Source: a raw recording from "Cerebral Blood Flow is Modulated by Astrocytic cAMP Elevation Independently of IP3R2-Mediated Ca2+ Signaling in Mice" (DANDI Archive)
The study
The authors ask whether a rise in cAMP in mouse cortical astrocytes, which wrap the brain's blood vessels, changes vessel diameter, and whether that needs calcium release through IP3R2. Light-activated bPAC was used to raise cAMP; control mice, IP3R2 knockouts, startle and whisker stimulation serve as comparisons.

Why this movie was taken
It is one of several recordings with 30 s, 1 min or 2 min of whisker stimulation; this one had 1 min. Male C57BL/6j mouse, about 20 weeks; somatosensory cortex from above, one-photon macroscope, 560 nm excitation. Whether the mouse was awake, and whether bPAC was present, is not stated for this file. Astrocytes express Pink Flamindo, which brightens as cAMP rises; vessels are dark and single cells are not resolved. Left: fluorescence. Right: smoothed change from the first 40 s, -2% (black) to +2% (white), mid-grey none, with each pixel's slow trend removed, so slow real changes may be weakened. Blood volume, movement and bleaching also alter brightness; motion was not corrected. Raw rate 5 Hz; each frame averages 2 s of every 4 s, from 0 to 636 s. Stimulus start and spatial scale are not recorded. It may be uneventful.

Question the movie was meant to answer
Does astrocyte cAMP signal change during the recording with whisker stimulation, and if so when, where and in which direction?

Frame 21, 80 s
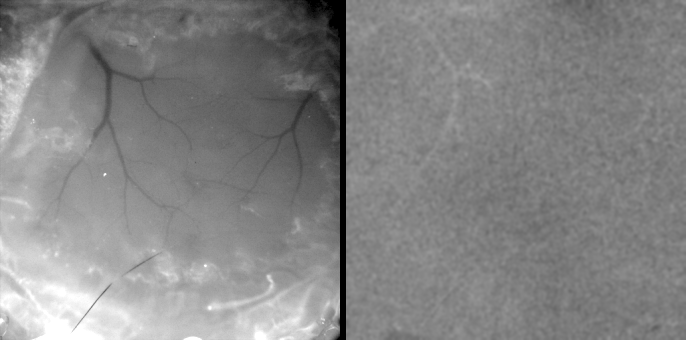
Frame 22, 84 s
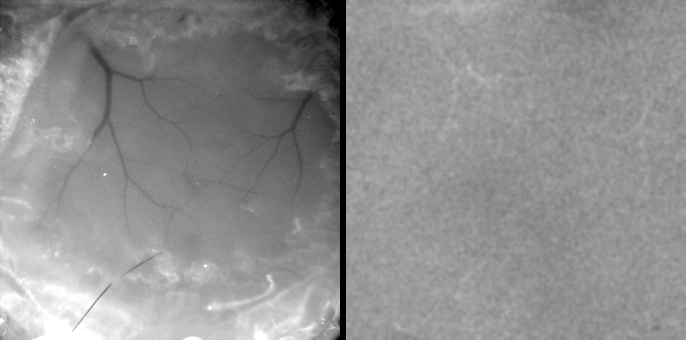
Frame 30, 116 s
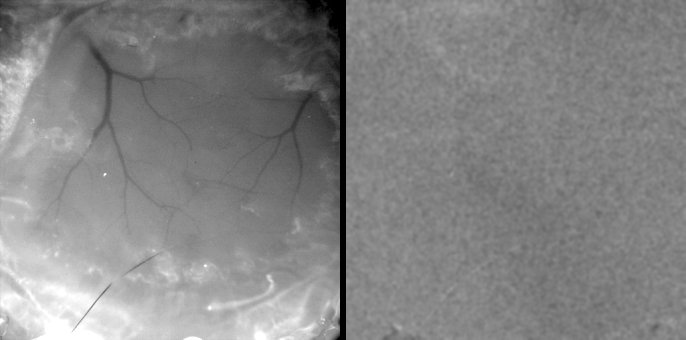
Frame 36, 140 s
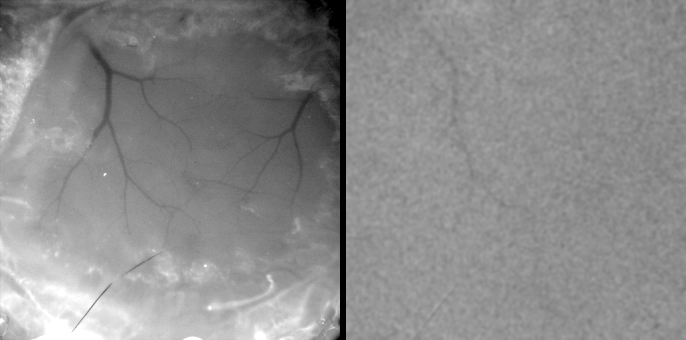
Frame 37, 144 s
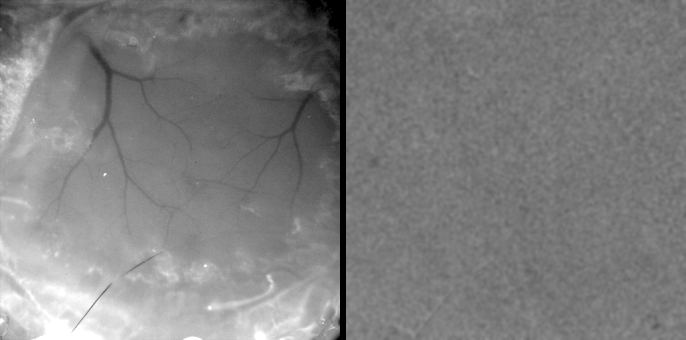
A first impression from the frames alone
Local darkening that lasts as long as the inferred one-minute whisker stimulus. Seen: a broad patch turns about 0.15% darker than its surroundings between 64 and 68 s, keeps its contrast while the whole field brightens, is still clear at 124 s and gone by 132 s. Established: haemoglobin absorbs at 560 nm, and active barrel cortex gains blood volume. Inference: this is the barrel-field blood response; a local fall in astrocyte cAMP could add to it, and a small cAMP rise could be hidden beneath it. It is the only tissue change here that is both local and sustained. In the same mouse's two-minute recording the patch lasts about twice as long.

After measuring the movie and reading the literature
Whisker-touch cortex dims for as long as stimulated
A faint patch of mouse cortex becomes about 0.1% dimmer than its surroundings for about one minute (two minutes in the same mouse's two-minute recording), most likely because extra blood in the stimulated area absorbs light rather than because astrocyte cAMP falls.

First, what could not be tested. Haemoglobin was not measured, no cAMP-insensitive fluorophore was recorded, no unstimulated movie was available, the barrels were not mapped, and the stimulus start is not stored. The cause below is an inference.

When whiskers are moved, the cortex that receives their input draws in more blood. Blood absorbs the light used here, so a fluorescent sensor can look dimmer with no change in cAMP.

The patch is there. It starts at about 68 s and is gone by 132 s. With its outline taken from the same mouse's two-minute recording, it is about 0.10% darker than its surround for the whole minute, against variation of 0.01%; the untreated fluorescence panel shows it too. No shifted outline is deeper, and an outline drawn from half the frames predicts the other half (-0.098%; later windows reach -0.013%). Averaging blurs its edges to about 4 s but could not create it.

It follows stimulus length in the four clear movies: 64 and 68 s for one minute, 120 and 120 s for two. These come from only two mice, because two recordings show the same vessels (r 0.997). The 30 s movie and the wild-type movie are weak. In the second mouse the patches overlap by only 0.34.

The time course suits blood: fast edges and a flat plateau. In five of five movies measured, a large vessel loses contrast at onset with under 1% change in width; after the stimulus it exceeds baseline contrast in three, and in a fourth only as a brief peak. A draining vein that became richer in oxygen, then poorer, would do this; its type is inferred. Published astrocyte cAMP rises are slower, peaking at about 33 s, though falls were not studied.

Some measurements point the other way. The darkening is relative: over the plateau the patch is brighter than baseline, only less so than its surround, and in the other movies it is brighter even at onset. A brighter surround therefore remains a rival. Sharpness falls about 1% during the stimulus, so slight defocus is not excluded. The patch is not the only local, sustained change, since a dark margin at upper right lasts about 80-108 s.

The source paper was not found in the open library. The phenomenon is known: uncorrected wide-field fluorescence during whisker stimulation is dominated by negative contrast from blood (PMC5003860). Only the sensor and the longer stimulus differ. The lesson is practical: a cAMP trace averaged over this area carries a stimulus-locked relative dip of about 0.1% and should be corrected for blood first.

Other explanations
A. Local fall in astrocyte cAMP as the main cause: about 4%. For: the indicator would dim. Against: fast edges, flat plateau; published astrocyte cAMP rises took about 33 s to peak and lasted about 118 s (PMC6981284), though falls were not studied there.
B. The surround brightens more than the patch (cAMP or other), or a local cAMP rise is hidden under blood: about 7%. For: both brighten over the plateau, the surround more (+0.26 v +0.16%), and at onset in 436, 444, 445, 440 and 441 the patch itself is brighter than baseline. My earlier argument that the patch falls absolutely holds only for the first frames here. Against: the contrast is already full at 68-72 s, stays flat while whole-field brightness swings, and ends abruptly.
C. Movement or defocus: about 2%. For: about 1% less sharpness during the stimulus. Against: shifts of at most 0.12 px in the four movies measured; vessel width nearly constant; the lost vessel contrast may itself explain the sharpness drop (inference).
D. Bleaching correction, averaging or display: under 1%; present in the left panel.
E. Scattering, flavin or pH quenching: about 1%; not testable here.

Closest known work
PMC5003860 (opened at passages): the nearest. Same: whisker stimulation in an awake mouse, wide-field fluorescence; its Fig. 7 caption says the uncorrected response is 'dominated by negative contrast corresponding to the haemodynamic response', and correction leaves only minor vessel artefacts. Differs: GCaMP in neurons, 5 s stimulus, averaged trials, measured haemoglobin. Left as new here: only the astrocyte cAMP sensor and the one- and two-minute stimulus.
PMC11177117 (opened at passages): whisker puffs, 565 nm-excited red indicator plus a green one; corrects for darkening when haemoglobin rises. Differs: 2 s stimulus, other indicators.
PMC4517464 (opened at passages): 16 s whisker stimulation in awake and anaesthetised mice raises total haemoglobin and lowers deoxyhaemoglobin in draining veins. Differs: reflectance only.
PMC7495356 (opened at passages): local barrel reflectance response to 10 s. Differs: no fluorescence.
PMC12119086 (opened at passages): stimulus-linked drops in inert GFP put down to blood. Differs: visual cortex, mainly two-photon.
PMC6981284 (opened at passages): Pink Flamindo astrocyte cAMP in vivo, slow rises. Differs: no whisker patch seen in passages.
PMC10487464 (opened at passages): awake thinned-skull macroscope, 560/40 excitation. Differs: plasma label, astrocyte calcium.

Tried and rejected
Detrending artefact: rejected, the left panel gives nearly the same curve. Lateral motion: rejected. Chance place or time: rejected here with shifted masks, sliding windows, blind search and split-half masks. Vessel-only darkening: rejected, tissue between vessels darkens more at onset (-0.148 v -0.101%) and about as much later. Defocus: not fully rejected, sharpness falls about 1%. Absolute fall as proof against a brighter surround: dropped, since it holds only at the start of this movie. Treating 440 and 441 as clear repeats: rejected, even after the split-half test, for drift and edge position. Treating 444 and 445 as two mice: rejected.

